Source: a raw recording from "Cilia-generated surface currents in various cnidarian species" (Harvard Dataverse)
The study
The authors filmed live cnidarians of many groups (corals, anemones, corallimorpharians, zoanthids, octocorals, hydrozoans, scyphozoans, cubozoans and a staurozoan) after applying fluorescent beads, to trace any water movement along the body surface. There are usually three specimens or colonies per species, with no recorded treatments or controls.

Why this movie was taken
It is one recording of that survey, showing live Stichopathes sp., colony #1, a whip black coral (an unbranched axis bearing six-tentacled polyps). A concentrated suspension of 63-75 µm beads was applied; when is not recorded. It is a single-view, magnified colour-camera video under red fluorescence lighting. Beads are bright dots, clumps or clouds, or discs when defocused, and glow makes them look larger. Cilia are not labelled and no tissue stain is recorded. Other objects may be substrate, dish or tools; the orientation is unknown and the round black border is the edge of the optics. Frames are 0.1001 s apart, 0.0 to 29.6 s, one in 3 kept, shrunk 4.50x and cropped; µm/pixel is unknown. Beads can also move by sinking, leftover flow or the animal's movements, and can stick in mucus; whole-view shifts and focus or brightness changes can come from the camera or operator.

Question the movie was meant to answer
Do beads move along the surface of this colony, and if so where, in which direction and how fast?

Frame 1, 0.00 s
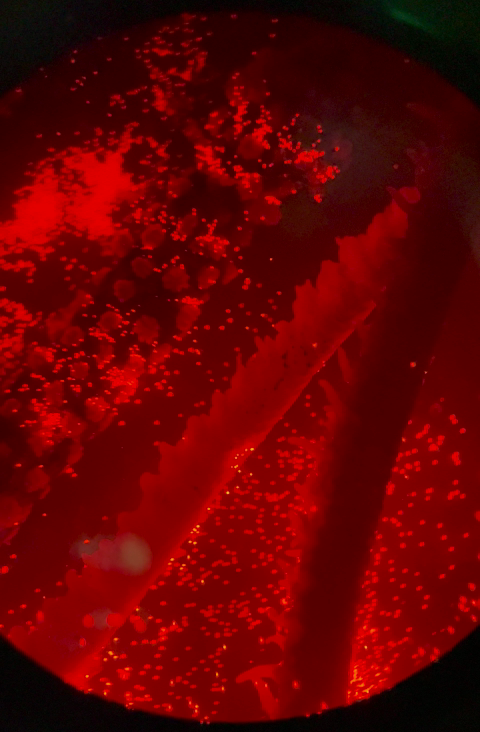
Stichopathes is a whip black coral: one unbranched axis of horny, chitin-and-protein skeleton sheathed in thin living tissue, from which small polyps extend six unbranched tentacles around a mouth. In black corals generally, the polyps catch zooplankton and particles with stinging cells and mucus, and tissue continuity and the gastrovascular system link neighbours. Cnidarian epithelia often bear cilia that can sweep mucus and water along the surface, clearing sediment or carrying food toward mouths. The beads test for such transport here; cilia and mucus are not labelled, so any surface current must be inferred from bead paths.

The colony now appears as a dark, straight column, probably the axis, with finger-like projections along one flank that look like polyp tentacles, partly extended. A paler, saw-edged band meets it at an angle; this may be another stretch of whip, but a reflection or shadow cannot be excluded. Beads are scattered on both sides of the axis and line parts of its bare flank and the band's smooth edge, while dense clouds lie farther away among rounded bodies of uncertain identity. The beads have therefore reached the colony's surroundings, but one frame cannot separate surface contact from background, or transport from settling.

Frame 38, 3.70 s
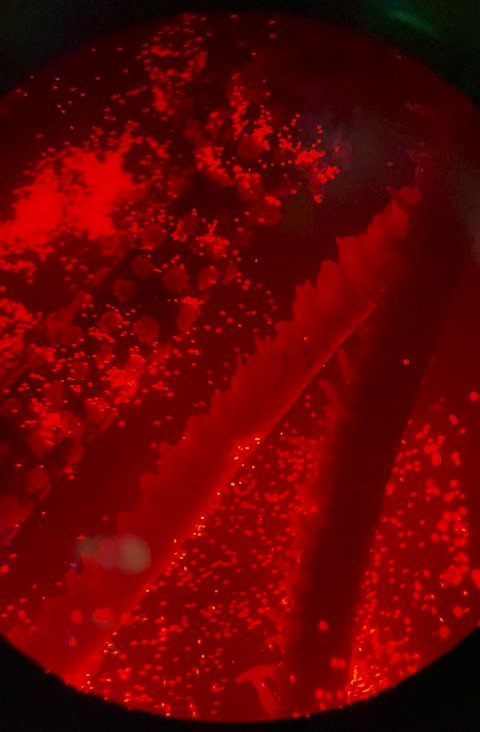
Water is carrying suspended beads across the colony, while a slower movement runs along the paler band that may be another stretch of whip. Large, defocused beads stream in from the bare-flank side, and some cross in front of the axis toward the tentacle side at a steady pace without turning to follow it. They are therefore probably in open water, pushed by leftover flow or by current from elsewhere, rather than carried by the axis tissue.

Several small beads at the band's smooth edge instead creep parallel to it, toward where it meets the axis. Because this path differs from the cross-axis drift and most surrounding beads stay put, a whole-view shift cannot explain it. If the band is tissue, cilia could be driving a surface current, but water deflected along the edge would look similar. The tentacles scarcely move, so polyp contraction is unlikely to be the driver, and no bead capture is evident.

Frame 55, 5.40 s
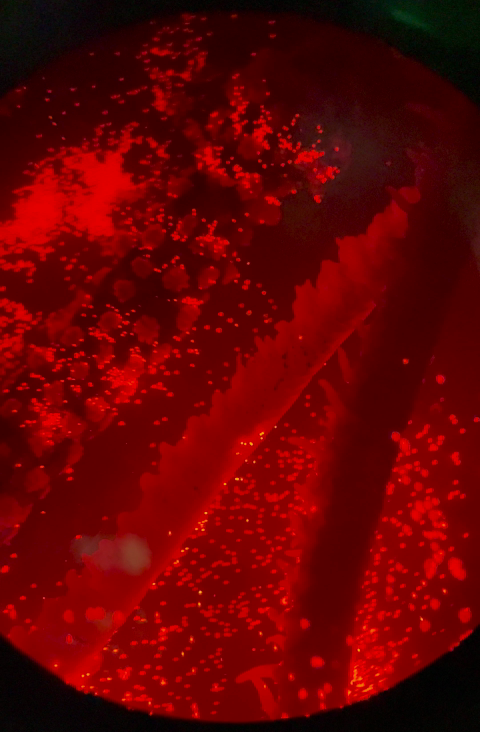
Two bead movements persist, and they oppose each other sideways, so the bulk drift that carries the defocused beads cannot by itself be pushing the beads on the band. Large discs on the bare-flank side keep closing on the axis, some reaching its edge, and those already in front of it move on toward the tentacle side. The upper ones travel roughly one and a half times as far as the lower ones, as expected of uneven open-water flow.

Along the band's smooth edge, most small beads advance toward the junction, typically at about a quarter of the lower discs' speed; the fastest, pulling ahead of its cluster, reaches a little over half. If the band is living tissue, ciliary transport is plausible; a local return eddy remains possible.

Beside the forked projection on the lower axis, one small bead also moves against the drift, in toward the tissue between tentacles. Polyp cilia drawing water inward could do this, though a wake behind the axis could too.

One bead over the upper axis barely moves, probably stuck to tissue or mucus. The tentacles hold their posture, giving no sign of a feeding response.

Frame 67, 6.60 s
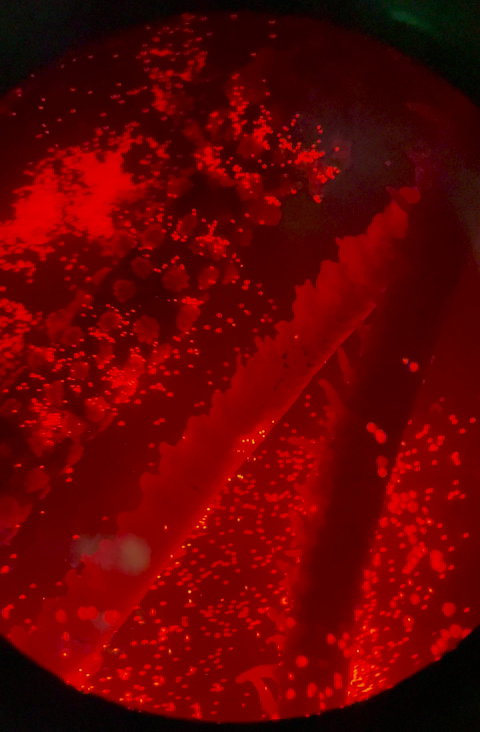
Open-water drift is still carrying beads across the axis, and the colony shows no sign of steering it. A clumped pair of discs that sat at the bare flank at 5.40 s is now well in front of the axis, and a second pair has followed. Their paths run nearly straight across the whip with only a slight tilt toward the junction, and they neither pause nor bend at the edge. Tissue-driven flow would more likely slow or redirect beads close to the surface, so these discs probably ride above it. Discs near the lower axis cover about two-thirds of that distance.

Another disc has nearly caught up with the almost motionless bead over the upper axis. That fits a bead held by tissue or mucus beneath moving water, though its depth is unknown.

At the band's smooth edge most small beads still creep toward the junction, at roughly a tenth to a fifth of the upper discs' speed, including those in the cluster nearest the junction. The movement is therefore continuous so far, as ciliary transport would be, although a steady return eddy would look the same. The tentacles remain still.

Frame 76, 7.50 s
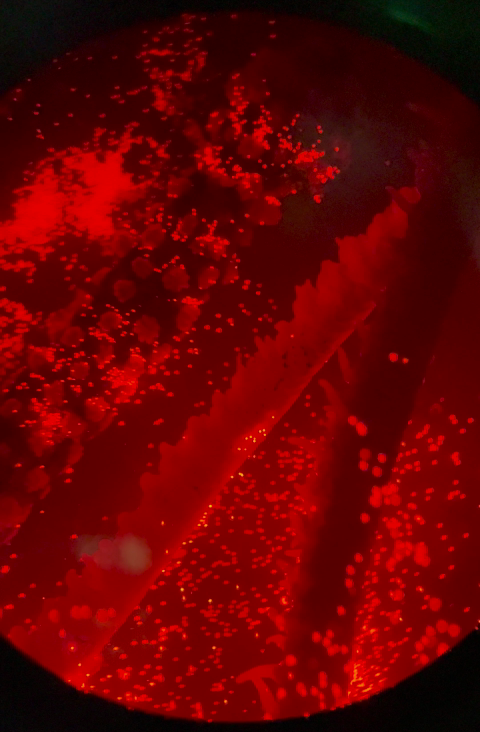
The overtaking at the upper axis supports the earlier reading that open water is sliding over the colony. The drifting disc has now passed the near-motionless bead, which has stayed in place without being nudged or carried along. The two are therefore probably at different depths, the bead held by tissue or mucus, or resting in slow water close to the surface, and the disc riding above it.

More discs have crossed the bare flank and spread over the axis without slowing or gathering at its edge. Drift weakens modestly along the whip: upper discs tilt toward the junction, while lower ones cover roughly three-quarters as much ground and move almost straight across. Discs over the far end of the band also drift the same way, more slowly, so this current extends well beyond the axis.

Small beads along the band's smooth edge keep creeping toward the junction, at about a tenth to a seventh of the discs' speed. One that had been drifting in from the gap stops its sideways motion on reaching the edge and heads along it. Capture of a drifting bead by a separate edge stream fits ciliary flow, if the band is tissue, or a return eddy. The tentacles remain still, with no visible capture.

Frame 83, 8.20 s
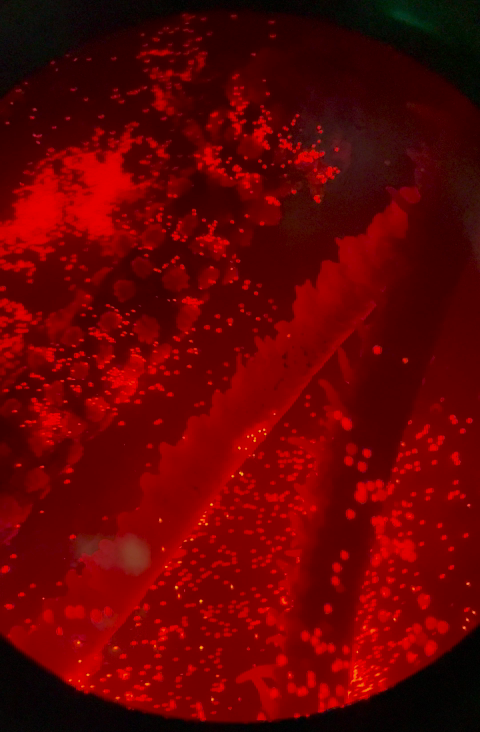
Suspended beads are now reaching the polyp-bearing flank, and the polyps give no visible response. The leading pair of discs has crossed nearly the whole axis to its tentacle-side edge, close to the upper tentacles, without slowing or being caught, and no tentacle bends toward it. These discs probably pass above the tentacles, so they may never have touched the stinging cells; the lack of capture therefore says little about feeding ability.

The held bead over the upper axis has stayed put while the disc that overtook it has moved well clear, strengthening the case for moving water above a bead that is stuck or in slow water. Drift fades gradually along the whip: discs partway down move nearly as fast as upper ones, and those lower down at about three-quarters of that pace.

Beneath this, the edge stream on the pale band continues. Most beads at its smooth edge, including the cluster nearer the junction, advance at about a tenth of disc speed, and the bead that turned at the edge now gains ground along it. If the band is whip, this is slow, one-way surface transport along the side without polyps.

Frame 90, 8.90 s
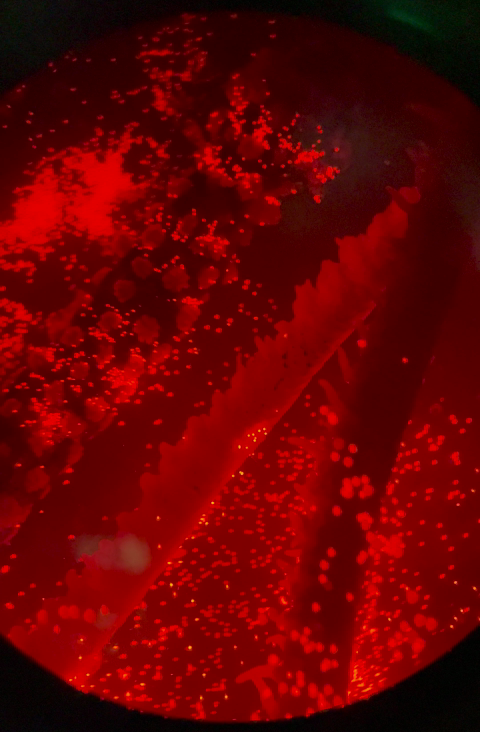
The leading discs are now crossing the polyp-bearing edge, the part of the colony where capture would be most likely, and open water still carries them on. The front pair has moved off the dark axis to overlap the base of an upper tentacle, without slowing, turning toward the polyp or making the tentacle bend. This suggests they pass above the tentacles, though brief contact without adhesion or a feeding response cannot be excluded.

The single disc that overtook the held bead has also reached the tentacle side, near the junction with the band, while that bead has still barely moved. New discs from the bare flank have come onto the axis behind the others. The drift remains steady, with the same gradient: upper discs tilt toward the junction, and the lowest cover a little over half their distance.

Beads at the band's smooth edge still advance toward the junction, mostly at under a tenth of disc speed, with one leader at about a quarter. Such a small step is easy to mistake for rest, but it keeps the same direction, against the sideways drift, so slow surface transport along the band remains a live explanation.

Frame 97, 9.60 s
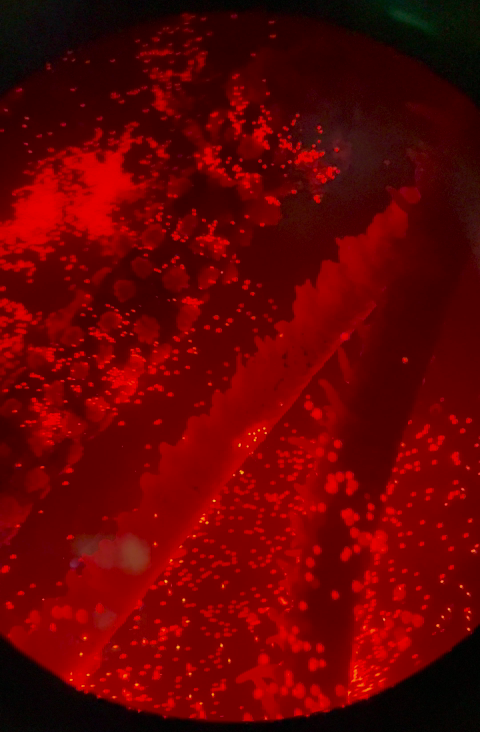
Open water has now carried beads past the whole polyp-bearing flank, with no capture by the polyps visible. The leading pair has slipped beyond the base of the upper tentacle into the gap between axis and band at its earlier pace, and the tentacle keeps its posture. Any contact was therefore too brief or weak to hold a bead, though passage above the tentacles remains the simpler explanation.

The single disc ahead of them has left the axis and now overlaps the band's smooth edge near the junction. It arrived obliquely with the cross-axis drift and has not turned along the edge. A small sharp bead, by contrast, is now running along that edge toward the junction at about half the disc's speed, ahead of a cluster that creeps after it at about a tenth. Disc and bead are therefore in different layers, and the faster bead may sit farther out in a thin stream beside the surface.

The held bead on the upper axis still does not follow. A loose clump on the bare flank is edging onto the axis, and the lowest discs cover about three-quarters of the upper discs' distance.

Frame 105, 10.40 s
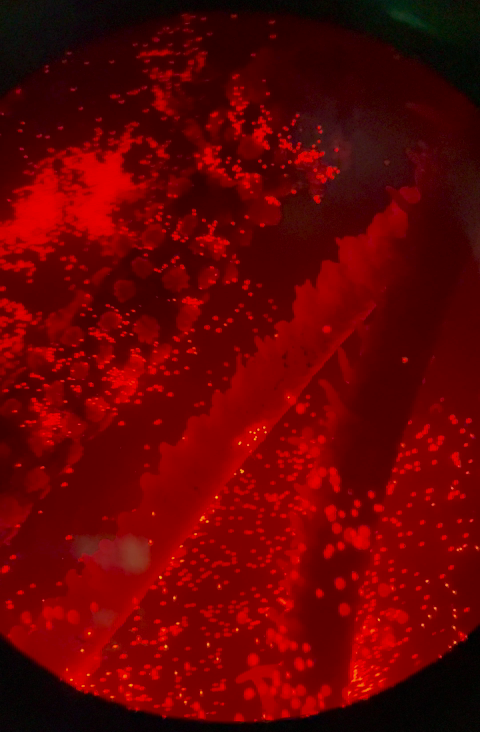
Open water now carries beads over the pale band as well as the axis, and neither changes their course. The single disc that overlapped the band's smooth edge at 9.60 s has continued onto its face, keeping its pace and slight tilt toward the junction. One of the leading pair has reached the same edge further from the junction.

Beneath them, the stream along that edge goes on: a small sharp bead runs toward the junction at about 60% of disc speed, while most clustered beads behind it creep at about a tenth. The discs most likely pass above this stream and tell us nothing about cilia on the band; the small beads are the informative ones.

Some sharply focused beads beyond the bare flank also drift toward the axis about as far as the discs do, so the current is not confined to defocused beads. A loose clump has moved from the bare flank onto the axis without gathering at its edge. The lowest discs cover about two-thirds of the upper discs' distance.

The held bead remains fixed, and the polyps show no clear contraction or capture.

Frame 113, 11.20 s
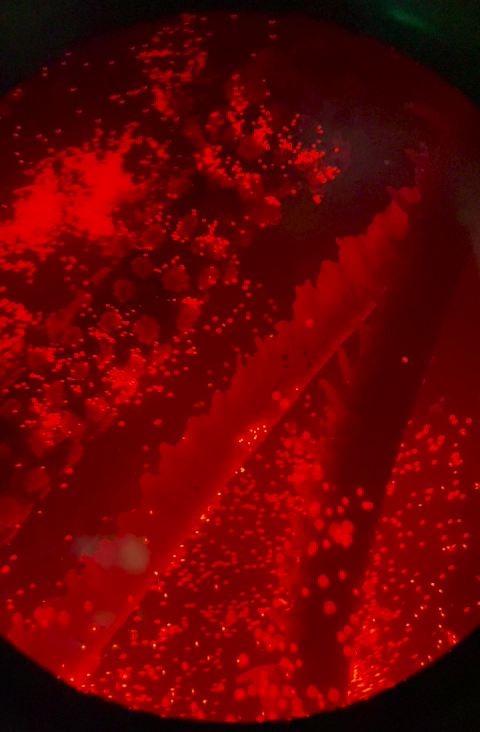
Open water keeps carrying beads off the axis and over the pale band, and the colony still shows no sign of diverting this upper layer. The single disc is now further across the band's face, and both of the leading pair overlap the band's smooth edge. All cross without turning along the edge.

The small beads at that edge do the opposite: one runs on toward the junction at about two-thirds of disc speed, and most clustered ones follow at about a tenth. Their direction has not changed while discs pass overhead, so the edge stream is steady. Cilia on the band, if it is tissue, could drive it; a lasting backflow remains possible.

Drift along the axis now looks patchy rather than steadily weaker away from the junction. Discs well down the axis and the large clump travel almost as far as the disc over the band, while some smaller beads higher up, nearer the bare flank, lag. Differences in depth probably contribute, with slower beads perhaps closer to the tissue.

The held bead on the upper axis remains fixed, and the visible tentacles neither bend nor contract, with no clear capture.

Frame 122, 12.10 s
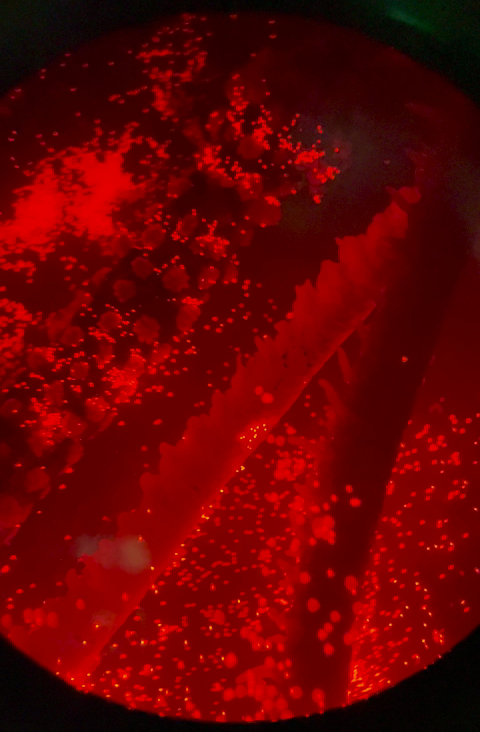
Open water is still moving the beads, and their different speeds now fit layers of flow at different depths. Over the axis, the large, strongly blurred discs and the clump cover about the same distance as the pair now crossing onto the band's face, while smaller, sharper discs beside them cover only about half. Since blur grows with distance from focus, the slower beads probably lie at another depth, perhaps nearer the tissue, where drag would slow the water.

The clump has reached the polyp-bearing side of the axis intact, without visible slowing or any clear tentacle reaction. Another disc has come onto the axis from the bare flank. On the lower axis, however, one small bead has come almost to a stop at the bare-flank edge while discs pass it, so it has probably touched tissue or mucus there, or entered nearly still water beside it.

The held bead on the upper axis remains in place. At the band's smooth edge, the leading small bead keeps running toward the junction and most clustered beads creep after it at about a tenth of disc speed, so slow transport continues there and not along the axis.

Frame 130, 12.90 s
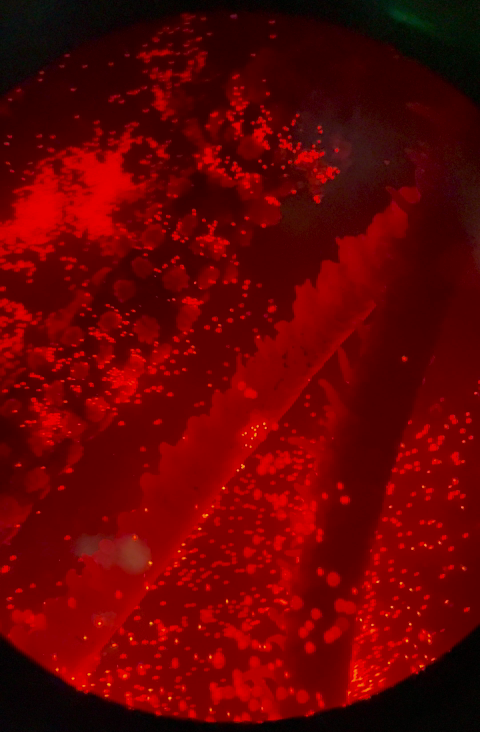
Open water has carried the loose clump off the axis and over the polyp-bearing flank, again with no visible response from the polyps. The clump keeps its earlier pace and slight tilt toward the junction. It blends into the brighter beads and tissue behind it, so its fading outline is probably lost contrast rather than capture or break-up. Smaller, sharper beads that overlapped its trailing edge now lag behind, having covered about half its distance. They were therefore probably not part of the clump but at another depth, which supports layered flow.

Large discs lower on the axis move nearly as far as the clump, and more have come in over the bare flank, so the current is still being supplied from that side. They pass the small bead stopped at the lower bare-flank edge, which stays behind.

The leading pair continues across the band's face. Beneath it, most beads of the smooth-edge cluster keep creeping toward the junction at about a tenth of the discs' speed, while farther down a bead that drifted in from the gap is losing its sideways motion over the band. The held bead on the upper axis stays put, and the tentacles keep their posture.

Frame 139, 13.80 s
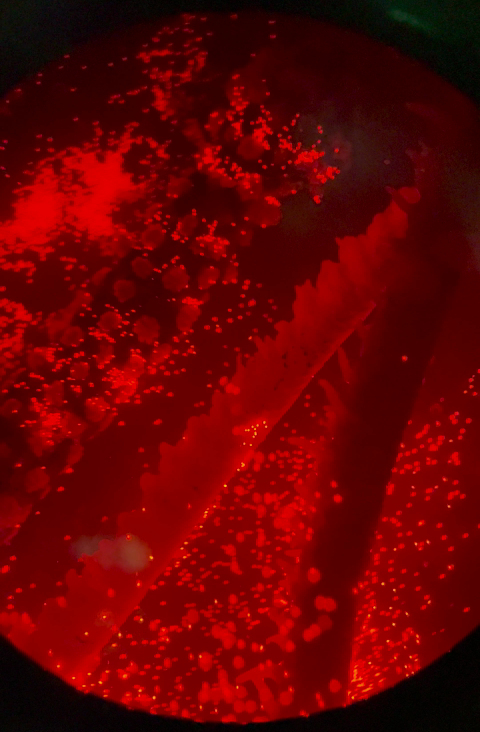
Open water has now carried the leading pair of discs across the whole face of the pale band to its saw-edged side, with no sign that the band steers or catches them. If the band is whip tissue, those teeth could be partly contracted polyps, so this would be a second row of possible feeders passed without a response: the teeth keep their shape, and the pair neither slows nor turns along them. Passage above the teeth remains likely.

A lower layer behaves differently. A sharp bead that drifted in from the gap has reversed its sideways motion just inside the band's smooth edge and now heads along the band toward the junction, at a little over a quarter of disc speed, and most edge beads keep creeping the same way. This turn is what a current running along the surface, ciliary or otherwise, would produce.

Over the axis, the large blurred discs keep pace with the pair, while two smaller, sharper beads cover only a little over a third of the distance. Several sharp beads drifting in at full speed beyond the bare flank vanish exactly at its edge, so they probably pass behind the opaque axis or into its shadow. The held bead stays put, and the visible tentacles do not bend.

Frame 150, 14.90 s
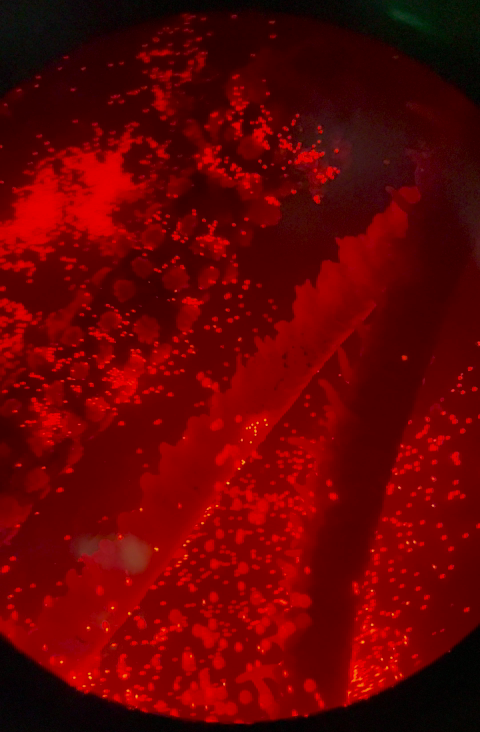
Open water has carried the large discs from the axis onto its polyp-bearing flank, and the polyps again show no visible capture or bending. The joined pair on the lower axis reaches that edge without slowing, and the loose clump is now recognisable in the gap beyond, still moving at the same pace. Its passage supports the earlier view that it faded from lost contrast, not capture. The leading pair has also passed beyond the band's saw-edged side.

Nearer the tissue, beads are slowing. The two smaller, sharper beads near the polyp side cover only about a fifth of the discs' distance, perhaps because they are entering slower water or weakly adhering, but they do not run along the axis as a surface current might carry them. At the lower bare flank, a second small bead has stopped beside the first, making adhesion to tissue or mucus there more likely.

Few large discs follow onto the axis, so their supply has thinned although the drift persists. The held bead stays fixed. On the pale band, the bead that turned inside the edge now speeds toward the junction at about two-fifths of disc speed, and most edge beads keep creeping, so transport there has not paused.

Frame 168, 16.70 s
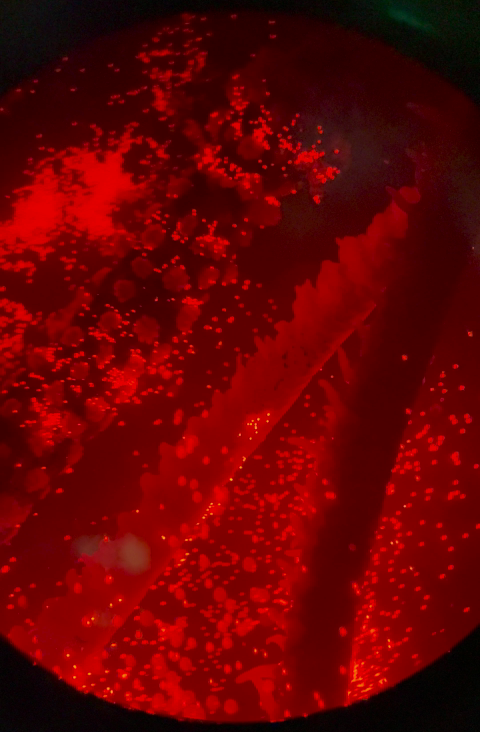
Slow movement along the pale band's smooth edge continues against the sideways direction of the open-water drift. Small, sharp beads on its lower stretch creep steadily toward the junction, covering roughly a fifth to two-fifths of the discs' distance, while those nearer the junction advance at only about a tenth. If the band is living tissue, cilia moving mucus or water could explain this creep; a return eddy or mirrored motion if the band is a reflection remain possible.

Open water still carries discs across the gap and the band's face at its earlier pace, but the dark axis is now almost clear of them. A group of sharp beads, drifting nearly as fast as the discs, vanishes one by one at the bare flank, probably passing behind the axis or into its shadow, so water moves past both faces of the whip.

The two smaller beads near the axis's polyp side have nearly stopped, which strengthens the case for settling into slow water or adhering. The held bead has not moved. Above the forked projection a small bead moves toward the axis, against the drift, as a polyp-scale inflow or wake would carry it. The upper tentacles keep their posture; the forked projection looks altered, but overlapping discs prevent calling it a response.

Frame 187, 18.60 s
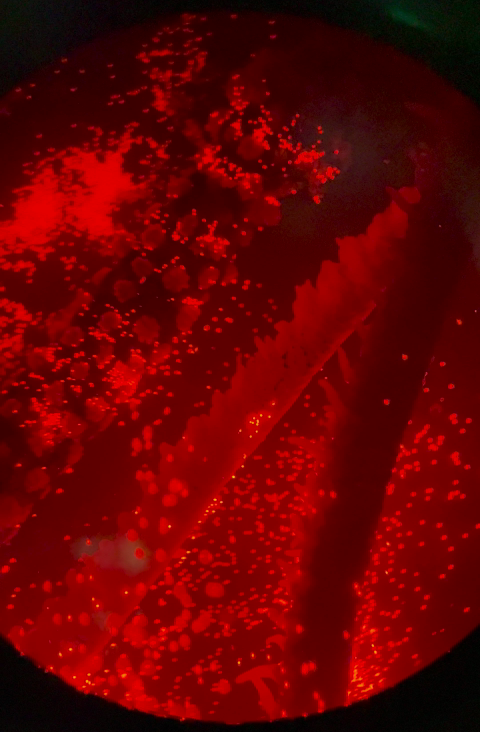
Beads on the pale band keep creeping toward the junction beneath the open-water drift. One sharp bead just inside the smooth edge of the lower stretch advances steadily, covering roughly a third of the ground that passing discs cover, against their sideways direction. Nearby edge beads move less, and the cluster nearer the junction creeps at under a tenth, though one bead has pulled ahead of it. If the band is tissue, uneven ciliary activity or beads held in patches of mucus could explain the spread of speeds, but local backflow or mirrored motion would not be excluded.

Overhead, discs leave the gap and cross the band past its saw-edge. A single bead and a small clump have also traversed much of the lower axis. More sharp beads drift up to the bare flank and vanish there, so the current is still being supplied from that side and probably also runs behind the axis.

The forked projection looks much the same with fewer discs over it, making overlap the likelier cause of its earlier change. Beside it, a small bead continues in toward the axis against the drift, as an inflow between polyps could carry it. The held bead has not moved, and no polyp visibly captures a bead.

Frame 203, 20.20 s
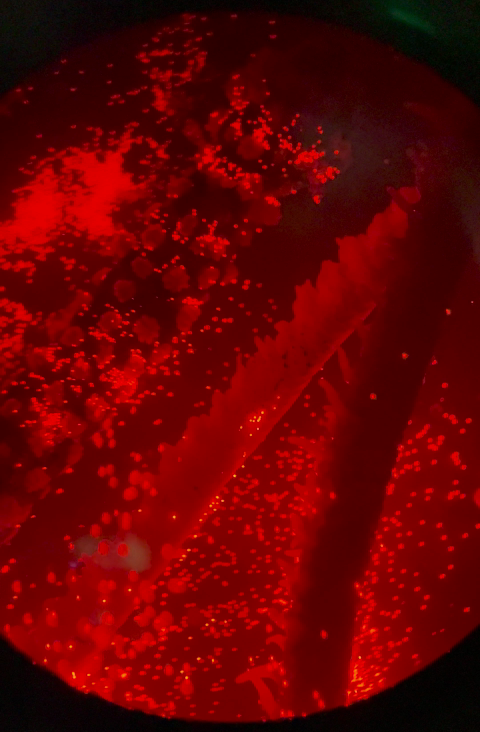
Beads on the pale band are still creeping toward the junction, against the sideways drift overhead. The sharp bead just inside the smooth edge again covers about 30% of the passing discs' distance, and the short row beside it follows by much less. Such unequal steps would fit beads held in mucus over patchily active cilia if the band is living tissue, but backflow close to the surface would also fit.

Open water carries large discs out of the gap and past the saw-edge at a steady pace. Smaller beads over the axis cover only about half that distance, again suggesting slower layers. A fresh disc enters beyond the bare flank, so the supply continues. A few sharp beads still vanish at that flank, and others now appear on the polyp side, as expected if they have passed behind the axis.

On the axis, the held bead and a small bead near the polyp side stay put, and no surface current along it is evident. At the forked projection, one bead reaches the tentacle's base after moving inward, while another farther out moves slowly away from the axis. That pairing resembles a small circulation between polyps. The tentacles keep their posture, with no visible capture.

